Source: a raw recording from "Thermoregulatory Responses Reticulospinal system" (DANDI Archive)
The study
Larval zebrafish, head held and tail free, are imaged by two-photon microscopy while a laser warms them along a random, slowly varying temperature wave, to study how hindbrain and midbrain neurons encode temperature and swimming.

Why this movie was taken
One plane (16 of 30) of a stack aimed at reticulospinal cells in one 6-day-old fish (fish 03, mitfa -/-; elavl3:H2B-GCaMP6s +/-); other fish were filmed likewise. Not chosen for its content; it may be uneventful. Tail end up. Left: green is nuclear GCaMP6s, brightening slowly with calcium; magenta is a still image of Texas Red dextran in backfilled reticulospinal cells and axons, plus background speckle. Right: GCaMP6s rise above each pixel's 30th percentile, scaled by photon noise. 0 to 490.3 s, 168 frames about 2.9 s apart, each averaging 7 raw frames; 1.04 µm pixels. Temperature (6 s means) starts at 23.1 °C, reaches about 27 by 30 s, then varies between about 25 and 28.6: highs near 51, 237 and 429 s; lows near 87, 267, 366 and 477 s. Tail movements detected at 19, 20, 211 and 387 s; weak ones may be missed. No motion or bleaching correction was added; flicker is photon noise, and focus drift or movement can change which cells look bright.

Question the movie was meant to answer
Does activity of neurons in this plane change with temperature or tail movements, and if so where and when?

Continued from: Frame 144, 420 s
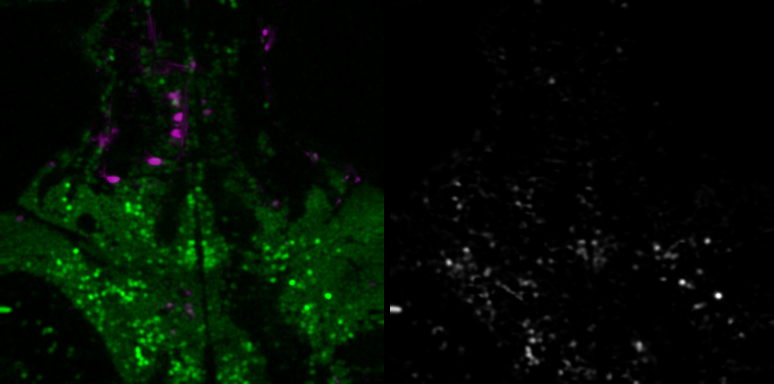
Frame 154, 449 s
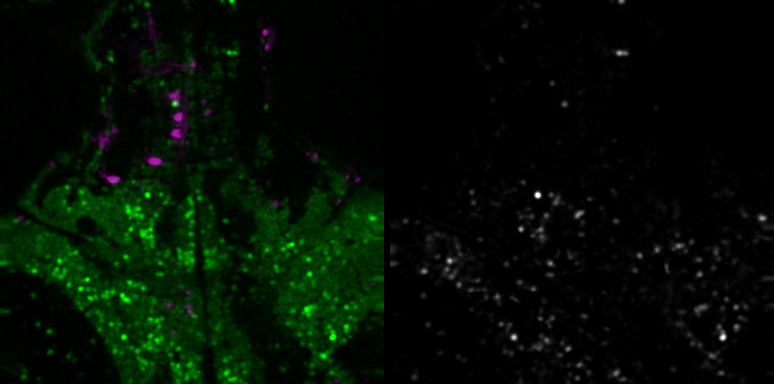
Near the 429 s temperature high, a string of neurons opposite the dextran row may respond to heat. Its nuclei strengthen by 426 s, peak at 429 to 432 s and fade through 440 s as cooling begins. However, thin arcs cross the plane at 426 to 429 s and give way to spots afterwards, so drift linked to temperature could mimic this. The far-rostral cluster on the row's side tracks warmth more consistently: it stays raised through the high and fades by 440 to 449 s, as it did after the two earlier warm periods.

Far lateral opposite the row, one neuron gives a good candidate calcium transient. It begins to brighten by 429 s, is very bright at 435 s, holds to 443 s and dims in place by 449 s. This could be a delayed response to the turn toward cooling, or spontaneous firing.

Just rostral to the dextran row, the nucleus that rose at earlier cooling phases brightens again from 443 s and is among the brightest in the plane at 449 s, while close neighbours hold position. Many rostral nuclei and the caudal pair opposite also change then, so a plane shift may contribute.

The signal at the caudal-most filled cell strengthens by 435 s and persists through 449 s without a detected swim, but it rises and falls with distant tissue, so it more likely reflects the plane.

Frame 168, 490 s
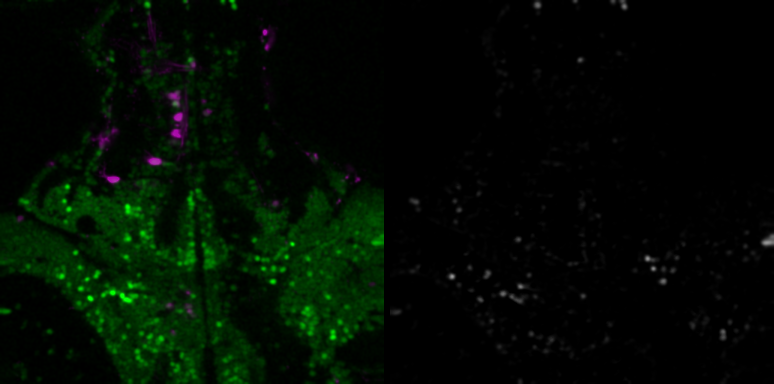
As the fish cools toward its 477 s low, rostral neurons opposite the dextran row probably carry a slow calcium event. Two lateral nuclei join a medial one by 455 s, all remain bright at 464 s, and they dim in place by 476 s. This resembles real clearance, and cooling or spontaneous input could drive it.

Just rostral to the row, the nucleus lit at 449 s fades by 464 s, as the temperature fall pauses, and brightens again at 476 s when it resumes, while the adjacent compact group holds. It has now risen with each major fall in temperature after the first minute, at 88, 176, 264, 358, 450 and 476 s, so it is the clearest candidate for a cooling response. A more lateral neuron there peaks at 470 s, and farther rostrally a cluster flares at 464 s and fades by 470 s.

By 484 to 490 s, as rewarming begins, nuclei across the plane give way together, the dark gap beside the midline widens, and a new cluster appears opposite, so displacement dominates. The signal at the caudal-most filled cell is lost in the same step. Temperature-linked plane shifts therefore keep even the repeated cooling response short of proof.

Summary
In other work on larval zebrafish, heat signals reach hindbrain neurons that shape swimming, and reticulospinal neurons carry the commands to the spinal cord. Here, nuclear GCaMP6s reports slow, smoothed calcium changes, mostly in rostral tissue.

All three detected swims were followed by a rise in rostral hindbrain neurons, strongest on the dextran row's side, and by a short column along the row. The column included the middle dextran-filled cell and nuclei just beyond the row's ends. It faded within seconds, the hindbrain over about 10 to 30 s. Many of the same hindbrain nuclei rose at 247 to 255 s without a detected swim or the column.

One nucleus just rostral to the row rose near 88, 176, 264, 358, 450 and 476 s, each time with falling temperature. A far-rostral cluster on that side was raised in the warm periods at about 15 to 65, 211 to 255 and 400 to 435 s. The tissue itself also moved along the body axis by up to about 5 µm, partly with temperature.

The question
The movie gives a fairly clear answer for swimming and a provisional one for temperature. Swim-linked activity is likely: the second and third swims changed the nuclei in a closely similar pattern, with gains far outnumbering losses, and the second swim barely shifted the tissue. The first swim's wider pattern is harder to separate from drift. Two other fish also brightened at each swim tested, more than at swim-free times. Whether the signals are motor, sensory feedback or arousal cannot be told. The middle filled cell is a good candidate for reticulospinal recruitment; the other filled cells are not secure.

For temperature, the far-rostral cluster on the row's side follows level and the nucleus rostral to the row follows cooling, both beyond chance alignments. But many nuclei change together with the rate of temperature change, as a thermally driven focus shift would produce. Temperature coding is therefore plausible but not proven, more doubtful for the cooling nucleus than for the cluster. Weak swims may have been missed.

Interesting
1. The nucleus just rostral to the row rises as water cools, then fades while it stays near 25.2 °C, at about 90 to 115 and 360 to 375 s. This suggests a signal of cooling rather than of cold. Confidence is moderate: close neighbours stay steady, but distant tissue explains part of its change. Test: image a calcium-insensitive nuclear marker alongside, with repeated cooling steps.

2. The middle filled cell brightens at every detected swim for about 3 to 6 s, but not in the wider event at 247 s. That event could be a failed swim command, or a weak swim. Confidence is moderate for the swims and low for the explanation. Test: volumetric imaging with motion correction and tail-nerve recording.

3. The signal at the caudal-most filled cell comes and goes without swims, but it lies at that cell's edge and is almost fully predicted by tissue elsewhere. It probably reports the plane shifting with temperature change. Confidence is fairly high; the cause, perhaps thermal expansion, is a guess. Test: repeat the heating in a fish with the calcium-insensitive marker, with and without paralysis.

